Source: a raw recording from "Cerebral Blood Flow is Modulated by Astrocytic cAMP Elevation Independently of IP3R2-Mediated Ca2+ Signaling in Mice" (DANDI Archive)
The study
The authors ask whether raising cAMP in mouse cortical astrocytes, which wrap the brain's blood vessels, changes vessel diameter, and whether that needs calcium release through IP3R2. A bacterial adenylyl cyclase that makes cAMP under blue light (bPAC) is expressed in astrocytes by AAV.

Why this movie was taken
It is one of many one-photon recordings of bPAC and control mice given blue-light pulses of different lengths; it was not chosen for what it shows. A female C57BL/6j bPAC mouse, 11 weeks, under ketamine-xylazine, is filmed over somatosensory cortex from above with a macroscope. Astrocytes carry Pink Flamindo (560 nm excitation), brighter when cAMP rises; vessels are dark and single cells are not resolved. Left: fluorescence. Right: smoothed brightness change from the first 18 s (mid-grey none, white brighter, black dimmer; range ±27.6%). Blue light is on from 18.9 to 21.9 s; an even flash then is light leaking into the camera. Each frame averages 4 raw frames (0.8 s per frame, 0 to 119.2 s), an excerpt of a longer recording. Motion and bleaching are not corrected; blood volume, movement and bleaching also alter brightness. Scale not recorded; the view may be rotated or mirrored.

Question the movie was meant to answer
Does the astrocyte cAMP signal change around a 3 s blue-light pulse and, if so, where, when and for how long?

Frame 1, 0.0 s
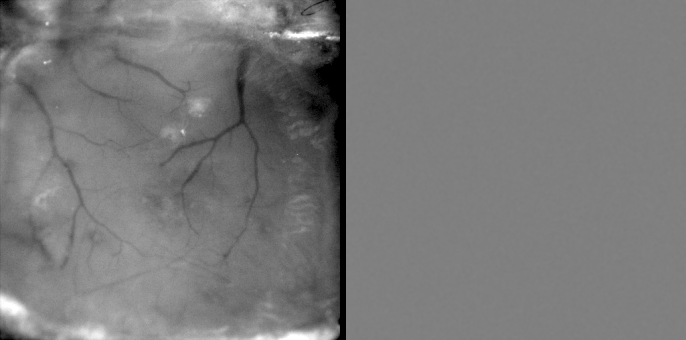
Astrocytes tile the somatosensory cortex beneath this window, and their endfeet wrap the vessels that feed it, so a chemical change inside them could reach the vessel wall. Their cAMP normally reflects a balance between adenylyl cyclases, often driven by receptors for transmitters such as noradrenaline, and phosphodiesterases that break it down. bPAC adds a cyclase that bypasses those receptors: blue light should make it convert ATP to cAMP, and after the light ends its activity should decay within tens of seconds (known from other work) while phosphodiesterases clear the product. Pink Flamindo in the same astrocytes reports the outcome as a population signal.

The astrocytes are now at rest, before any blue light, under ketamine-xylazine; xylazine, an α2-agonist, probably lowers noradrenergic drive. Their fluorescence forms a diffuse sheet crossed by branching surface vessels, dark largely because haemoglobin absorbs the light. The change map is almost uniformly mid-grey, so cAMP signal here matches its average over the first 18 s, with no local rise. That says nothing about absolute cAMP: the bright patches could be stronger sensor expression or tissue autofluorescence. The vessels show which way blood is routed but not its flow, and changes in blood volume could later mimic a sensor change.

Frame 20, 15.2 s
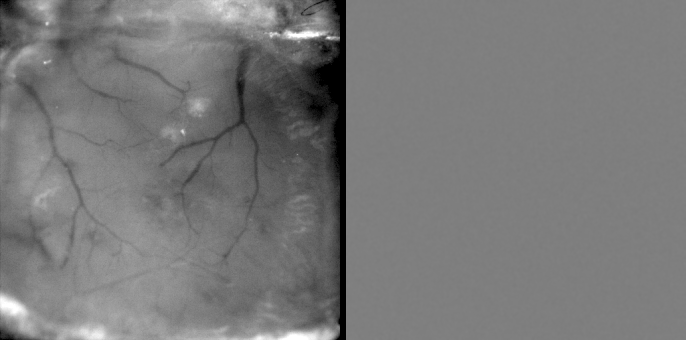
The astrocytes hold a steady resting state through the 15 s before the pulse: the change map stays flat at every point, with no patch, wave or vessel-aligned rise or fall. cAMP production and breakdown are therefore probably balanced on this timescale. The 560 nm light that excites Pink Flamindo is evidently not driving a visible build-up of cAMP through bPAC, as expected for a cyclase that absorbs blue light, although any plateau reached before this excerpt would go unseen.

The surface vessels keep the same course and apparent width, so no large swing in blood volume or shift of the brain is confounding the signal, and bleaching is too slow to show. The limit is sensitivity: changes of about a percent would vanish on this scale, and single-astrocyte fluctuations would be averaged away. A clear change after the blue light would thus stand out from this quiet baseline.

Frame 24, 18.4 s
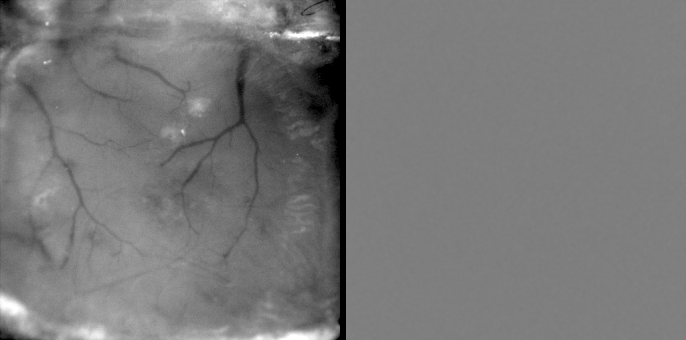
The astrocytes did not visibly change: they are still at rest in the last moment before the blue pulse, with the change map flat over both the tissue and the vessels and no flash yet from the blue light. bPAC is therefore probably still in its low-activity dark state, with the cells' own cyclases and phosphodiesterases holding cAMP near its earlier level. No gradual rise or fall leads into the pulse, so a sustained change beginning afterwards could not easily be put down to a trend already under way.

The surface vessels also keep their course and apparent width, giving no sign of a large haemodynamic shift just before stimulation. Small changes in calibre, or in the capillaries below, would not be resolved here.

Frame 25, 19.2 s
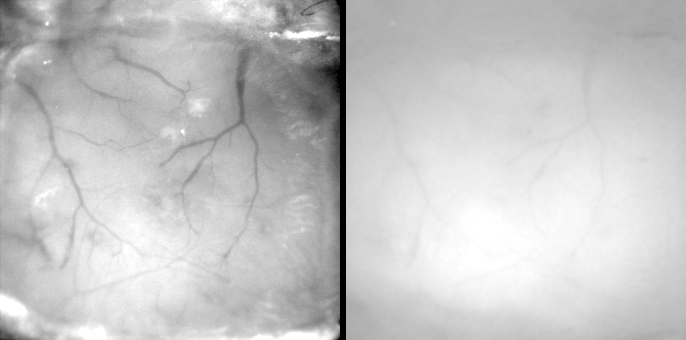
The blue light has now reached the astrocytes, so bPAC has probably left its dark state and begun converting ATP to cAMP; in neurons, cAMP-gated currents driven by bPAC peak about 1.2 s after a flash begins (PMC8522238). The whole field brightens within one frame, including the rim beyond the cortex. Much of this jump is blue light leaking into the camera, because a control mouse given the same pulse brightens just as suddenly.

Leak is probably not all of it. In another recording of this mouse, a 0.2 s pulse lifts Pink Flamindo by about 13% within a second of the light ending, so early cAMP could already be adding to the brightness here. The two cannot be separated by eye in this one frame.

The jump is strongest over one broad area of cortex and weaker along the surface vessels. That could reflect the blue beam, absorption by blood, or more cAMP being made where more light falls, so it is not evidence of weaker cAMP in the endfeet. The vessels keep their course and apparent width, with no visible dilation or constriction.

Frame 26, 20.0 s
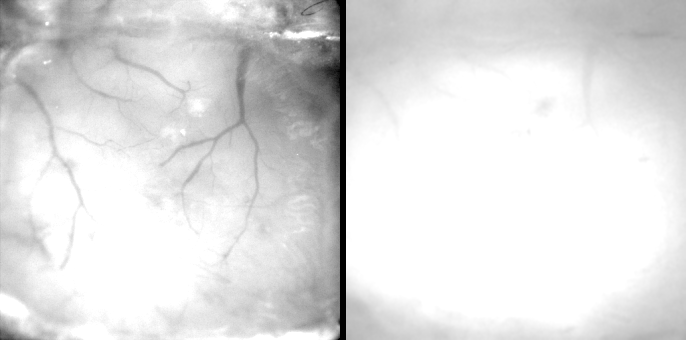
Blue light is still falling on the astrocytes, and their cAMP is probably now rising fast beneath the leak. The brightening has strengthened by a third to more than a half in tissue that is not saturated, and exceeds the map's range over about half of the mapped field, centred on the same area as before. In a control mouse given the same pulse, leak grows by only about 15% between these two frames, so most of the extra growth probably comes from Pink Flamindo binding newly made cAMP. That estimate borrows the leak's time course from another animal, so its size is approximate.

The tissue patches that were brightest at rest now show a smaller fractional rise than their surroundings. Light or sensor signal added on top of unresponsive fluorescence would produce this, and it need not mean weaker cAMP production there.

Surface vessels outside the saturated area keep their course and apparent width, so no large early diameter change is visible. Inside it, fine branches are washed out and their calibre cannot be judged.

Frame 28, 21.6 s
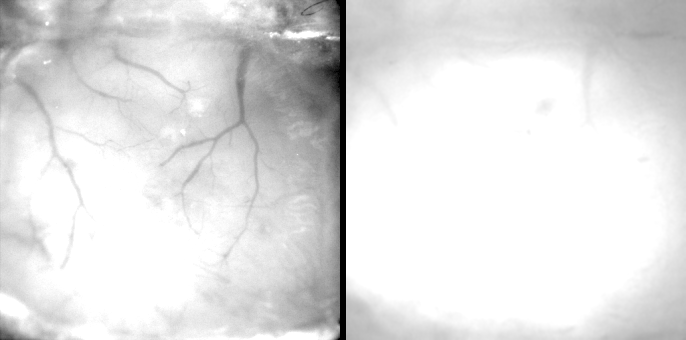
The astrocytes are near the end of their blue-light dose, and their Pink Flamindo response has probably already levelled off. The brightening grows a little further, then drops back, and the saturated area widens and shrinks with it over the same part of cortex. In a control mouse given the same pulse, leak dims by nearly a fifth in this last lit frame, so the drop reflects the light ending and not cAMP falling. Once leak of that shape is allowed for, the remaining signal barely changes over the last second or so.

A plateau while bPAC is still lit could mean that phosphodiesterases already match its output, or that the sensor is nearing its ceiling and can no longer report further cAMP. Saturation of the map prevents a direct reading over the centre.

No wave or vessel-aligned pattern separates from the flash, and the visible surface vessels show no clear change in course or width. That argues against a large, rapid dilation or constriction there, but leaves small diameter changes and deeper vessels untested.

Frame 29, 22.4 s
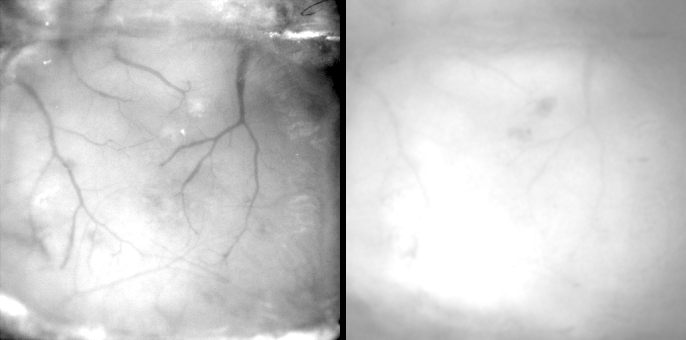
The astrocytes emerge from their blue-light dose with a large Pink Flamindo response already in place. The flash collapses within one frame, too abruptly for cAMP clearance and as expected when leaking light switches off, yet the signal still stands about 24% above rest over the central cortex. A control mouse given the same pulse keeps only about 2% in this frame, so roughly nine-tenths of what remains here is probably raised cAMP. The small rest could be the end of the leak or a brief direct effect of blue light on the sensor.

The response is strongest over one part of the cortex, where it still exceeds the map's range, and weaker along surface vessels and in patches bright at rest. The faint brightening of the rim is probably fluorescence scattered from the cortex. bPAC should keep making cAMP for some seconds in the dark (known from other work), while phosphodiesterases remove it.

Fine surface branches washed out by the flash are visible again, continuous and without obvious collapse. The large vessels keep their course and apparent width, so no large diameter response is evident yet.

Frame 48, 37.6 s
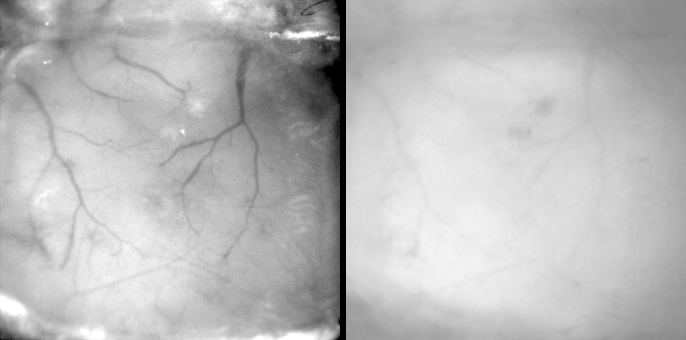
The astrocytes now show a sustained response: Pink Flamindo stays bright across most of the cortex almost 16 s after the blue light ended, when leak can no longer contribute. The simplest reading is that bPAC has raised cAMP throughout the lit population. A control mouse given the same pulse is back at its starting level by about 24 s, so a direct effect of blue light on the sensor cannot account for a signal this large and lasting.

Part of the quick early fall, up to about 25 s, matches that short light after-effect. Otherwise the signal declines very little, losing only about a tenth between 24 and 37.6 s. Such a plateau would be expected if bPAC, still active in the dark, keeps pace with phosphodiesterases, or if the sensor is near its ceiling and hides the first part of the clearance.

The elevation remains graded, from about 24% over the early centre to 7-17% toward the margin where the large vessel trunks enter, with no travelling wave. The patches bright at rest still change less without the flash, so that probably reflects fluorescence unresponsive to cAMP. Large vessels keep their apparent width, making blood loss from the tissue an unlikely cause of this brightening; small calibre changes remain unresolved.

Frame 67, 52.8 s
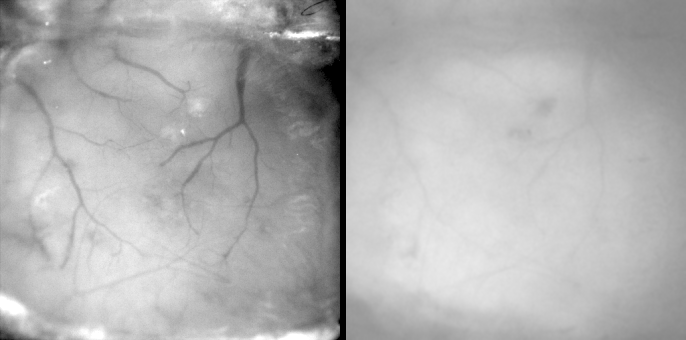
The astrocytes are slowly coming down from their cAMP rise, with recovery still far from complete about 31 s after the blue light ended, and they are beginning to do so unevenly. Pink Flamindo dims smoothly everywhere over these 15 s, without a sudden drop or rebound, but tissue along the margin where the vessel trunks enter loses about a fifth to a third of its elevation while the strongest area loses only about a tenth.

bPAC activity should by now have largely decayed: after a brief flash in neurons, the cAMP-gated current it drives halves in about 10 s (PMC8522238). Phosphodiesterases are therefore probably clearing more cAMP than is being made. If the strongest area holds the sensor near its ceiling, its gentle decline would understate how fast cAMP is falling there, whereas cells at the margin may already have dropped into the sensor's responsive range.

Slow drift contributes little, since control mice lose well under 1% over the same time. The large surface vessels keep their course and apparent width, so prolonged cAMP elevation has brought no obvious calibre change here; small changes would be missed.

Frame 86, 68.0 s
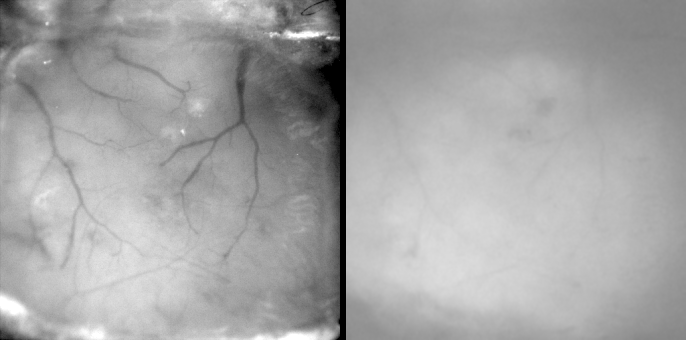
The astrocytes keep returning toward rest, and the gap between regions widens. Pink Flamindo dims across the whole cortex without rebound, and its average fall quickens from about 0.16% to 0.21% per second. The margin around the trunk ends of the surface vessels loses about 40% of its remaining elevation over these 15 s, while the strongest area on the opposite side loses little more than a tenth and stays well above baseline 46 s after the pulse.

A decline that speeds up is not what simple first-order cAMP clearance through a linear sensor would give. It fits a sensor leaving its ceiling as phosphodiesterases lower cAMP. Astrocytes at the margin probably received less blue light or express less bPAC, made less cAMP, and so left that ceiling sooner. In another recording of this mouse, a 0.2 s pulse gives a response only modestly smaller but far shorter, with the same margin-first order, which supports this view. Uneven phosphodiesterase activity could look similar, and the retreat need not mean cAMP is moving between cells.

The large surface vessels show no clear change in course or width, giving no support for a large blood-volume change, although capillaries are unresolved.

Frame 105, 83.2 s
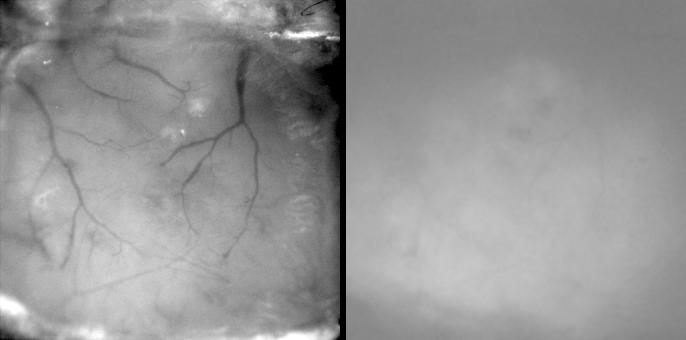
The astrocytes along the margin where the vessel trunks enter have now nearly returned to rest, while those across the middle and opposite side still hold a clear Pink Flamindo elevation, about 10-15%, 61 s after the pulse. Dimming is smooth throughout and has quickened again, to about 0.27% per second on average, with no rebound and no undershoot below baseline. The near-baseline zone widens inward, but its edge is uneven, with a lobe of tissue between the trunks lagging behind. This suggests that cells starting from different cAMP levels are each clearing their own, and so reach baseline at different times. Local differences in bPAC, light dose or phosphodiesterase activity could all produce this, and the movie cannot separate them.

The weaker-change lines over the vessels, and the patches bright at rest, fade as the surrounding tissue dims. They therefore probably mark places where the sensor signal is diluted or absorbed; a lasting dilation would tend to leave dark lines behind. The large vessels show no clear calibre change.

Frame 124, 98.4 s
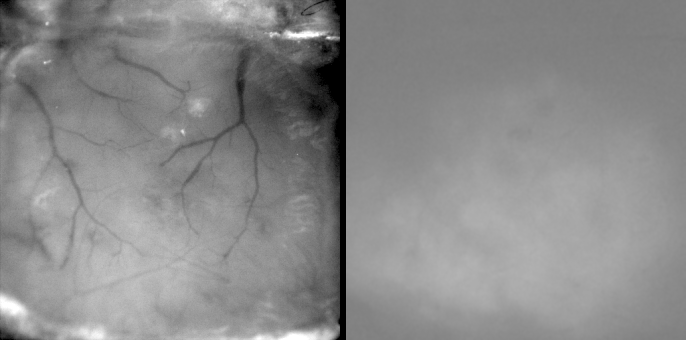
The astrocytes are still clearing their cAMP, and recovery remains incomplete 76 s after the pulse. Pink Flamindo falls by about 0.25% per second on average over these 15 s, among the fastest rates since the light ended, so this is not yet a slow tail. The lagging lobe between the vessel trunks is now close to baseline, while the middle and opposite side keep a reduced but definite elevation of about 5-10%. bPAC activated by the pulse should be almost inactive by now (known from other work), so the steady fall probably reflects phosphodiesterase clearance reported by a sensor no longer held at its ceiling, perhaps with slow release of cAMP from its binding proteins.

The remaining signal is patchy: broad areas stay brighter than the tissue between them, and they hold their places as they fade. Stationary patches suggest local differences in bPAC dose, sensor expression or clearance, rather than cAMP spreading between cells. The trunk-side margin sits near baseline. Control mice drift down by about 1% by this time, so a small leftover elevation there could be masked.

The large vessels show no clear change in width, so slow haemodynamic drift is not obvious, though capillary volume remains untested.

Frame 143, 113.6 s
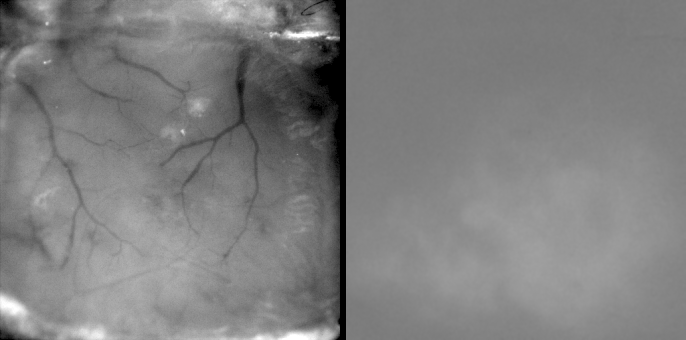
The astrocytes are still clearing the last of their cAMP: a 3 s light pulse has left a Pink Flamindo elevation that remains detectable about 92 s after it ended. The signal keeps falling at about 0.25% per second across the middle and opposite side, with no second rise, and the flank around the finer branches of one large vessel has faded towards baseline. What remains, about 4-6% at its strongest, is concentrated in a broad area beneath the other vessel tree and in a patch beside it. These stay in place as they shrink, so local differences in the amount of cAMP made or the rate of its breakdown still fit better than spread between cells.

The trunk-side margin is now about 1% below its starting brightness. Control mice without bPAC stimulation of cAMP drift down by about as much, so this is probably bleaching or another slow drift and not cAMP below its resting level. The same drift makes the remaining elevation elsewhere look slightly smaller than it is.

The large vessels keep their apparent width, so even this prolonged signal brings no obvious calibre change at this resolution.

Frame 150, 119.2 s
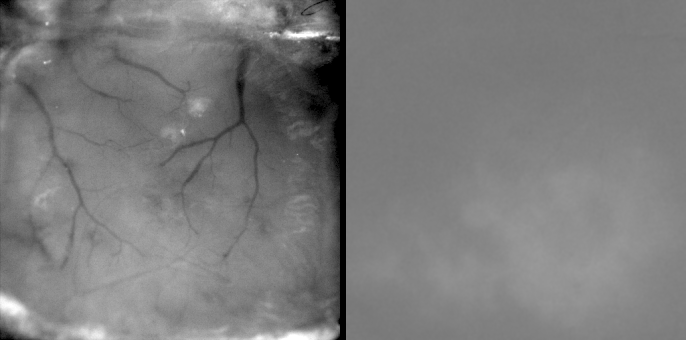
The astrocytes are still moving toward rest as the excerpt ends, and a faint Pink Flamindo elevation remains about 97 s after the 3 s pulse. Over these last 6 s the residue beneath one large vessel tree loses about a quarter, to some 3-4.5%, and the weaker patches near the other tree's finer branches lose about half or more. The trunk-side margin drops by only a few tenths of a percent, in line with the slow drift seen in control mice. Uniform bleaching would not produce this difference, so the loss is probably mostly phosphodiesterase clearance. The residue keeps its place, which again argues against visible spread between cells.

The movie therefore shows a broad sensor rise after blue light, uneven recovery lasting over a minute and a half, and an endpoint that lies beyond this excerpt. A control mouse given the same pulse shows no lasting rise, so bPAC-made cAMP is the likeliest source.

The large surface vessels show no obvious width change, but small or capillary responses, and any role of IP3R2 calcium release, remain untested here.

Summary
Astrocyte cAMP reflects a balance between adenylyl cyclases and phosphodiesterases. bPAC adds a light-driven cyclase, and Pink Flamindo reports the outcome across the astrocyte population. The signal was flat until 18.4 s, so 560 nm light caused no visible build-up. During the blue pulse (frames from 19.2 s) leaking light was mixed with the response; allowing for leak as seen in a control mouse, the sensor probably rose within the first second and levelled off before the light ended. At 22.4 s about 24% remained over the central cortex, and only about a tenth was lost between 24 and 37.6 s, as expected if bPAC stays active for a while or the sensor is near its ceiling. The decline then quickened, from about 0.15% to 0.25% per second, as phosphodiesterases presumably brought cAMP back into the sensor's range. Recovery was already uneven by 52.8 s. By 83.2 s astrocytes along the margin where the vessel trunks enter were almost at baseline, while the middle and opposite side stayed elevated. A faint, stationary residue remained at 119.2 s. The large surface vessels showed no obvious calibre change; small or capillary responses, and IP3R2, were not tested.

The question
Largely answered, except for the full duration. The astrocyte Pink Flamindo signal clearly rises around the pulse: it is flat at 0.0–18.4 s and broadly elevated from 22.4 s, when little or no leak remains. It covers most of the exposed cortex, is strongest over one central area, recovers first at the trunk-side margin (from about 52.8 s) and lasts longest across the middle and opposite side. Some elevation remains 97 s after the pulse (119.2 s), so full duration is unknown. Onset and early rise (19.2–21.9 s) can only be estimated beneath the flash, and saturation of the map, perhaps also of the sensor, obscures the peak. A control mouse given the same pulse returns to its starting level by about 24 s and then only drifts down by about 1.5%, so leak, bleaching or a direct effect of blue light on the sensor does not explain the lasting rise. Two other bPAC mice given this pulse show a similar slow response. bPAC-made cAMP is therefore the likeliest cause.

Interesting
1. Recovery is ordered in space: the trunk-side margin returns first, and the later residue stays in fixed patches. The same order appears in this mouse after a 0.2 s pulse, so it is a stable property of the preparation. Light dose, bPAC level or phosphodiesterase activity could set it. I am confident of the pattern, not the cause. Repeated pulses with a shifted beam, plus bPAC histology, would separate these.

2. The fall speeds up instead of slowing down, and the signal outlasts the pulse by over 90 s, longer than bPAC activity is expected to last. In this mouse a 0.2 s pulse gives a peak only modestly smaller, but returns near baseline by about 68 s. Sensor saturation is therefore likely, with the dose read out mainly as duration; saturated phosphodiesterases or cAMP buffering could add to it. I am confident of the shape, moderately so of saturation. Graded pulses with a lower-affinity sensor and phosphodiesterase inhibitors would test this.

3. Patches bright at rest respond weakly, even at 37.6 and 83.2 s, without the flash, yet fade in step with their surroundings. They may be autofluorescent tissue, or cells with overexpressed or already saturated sensor. The weak fractional change is clear; autofluorescence is only moderately likely. Two-photon spectral imaging and a saturating forskolin challenge would distinguish these.

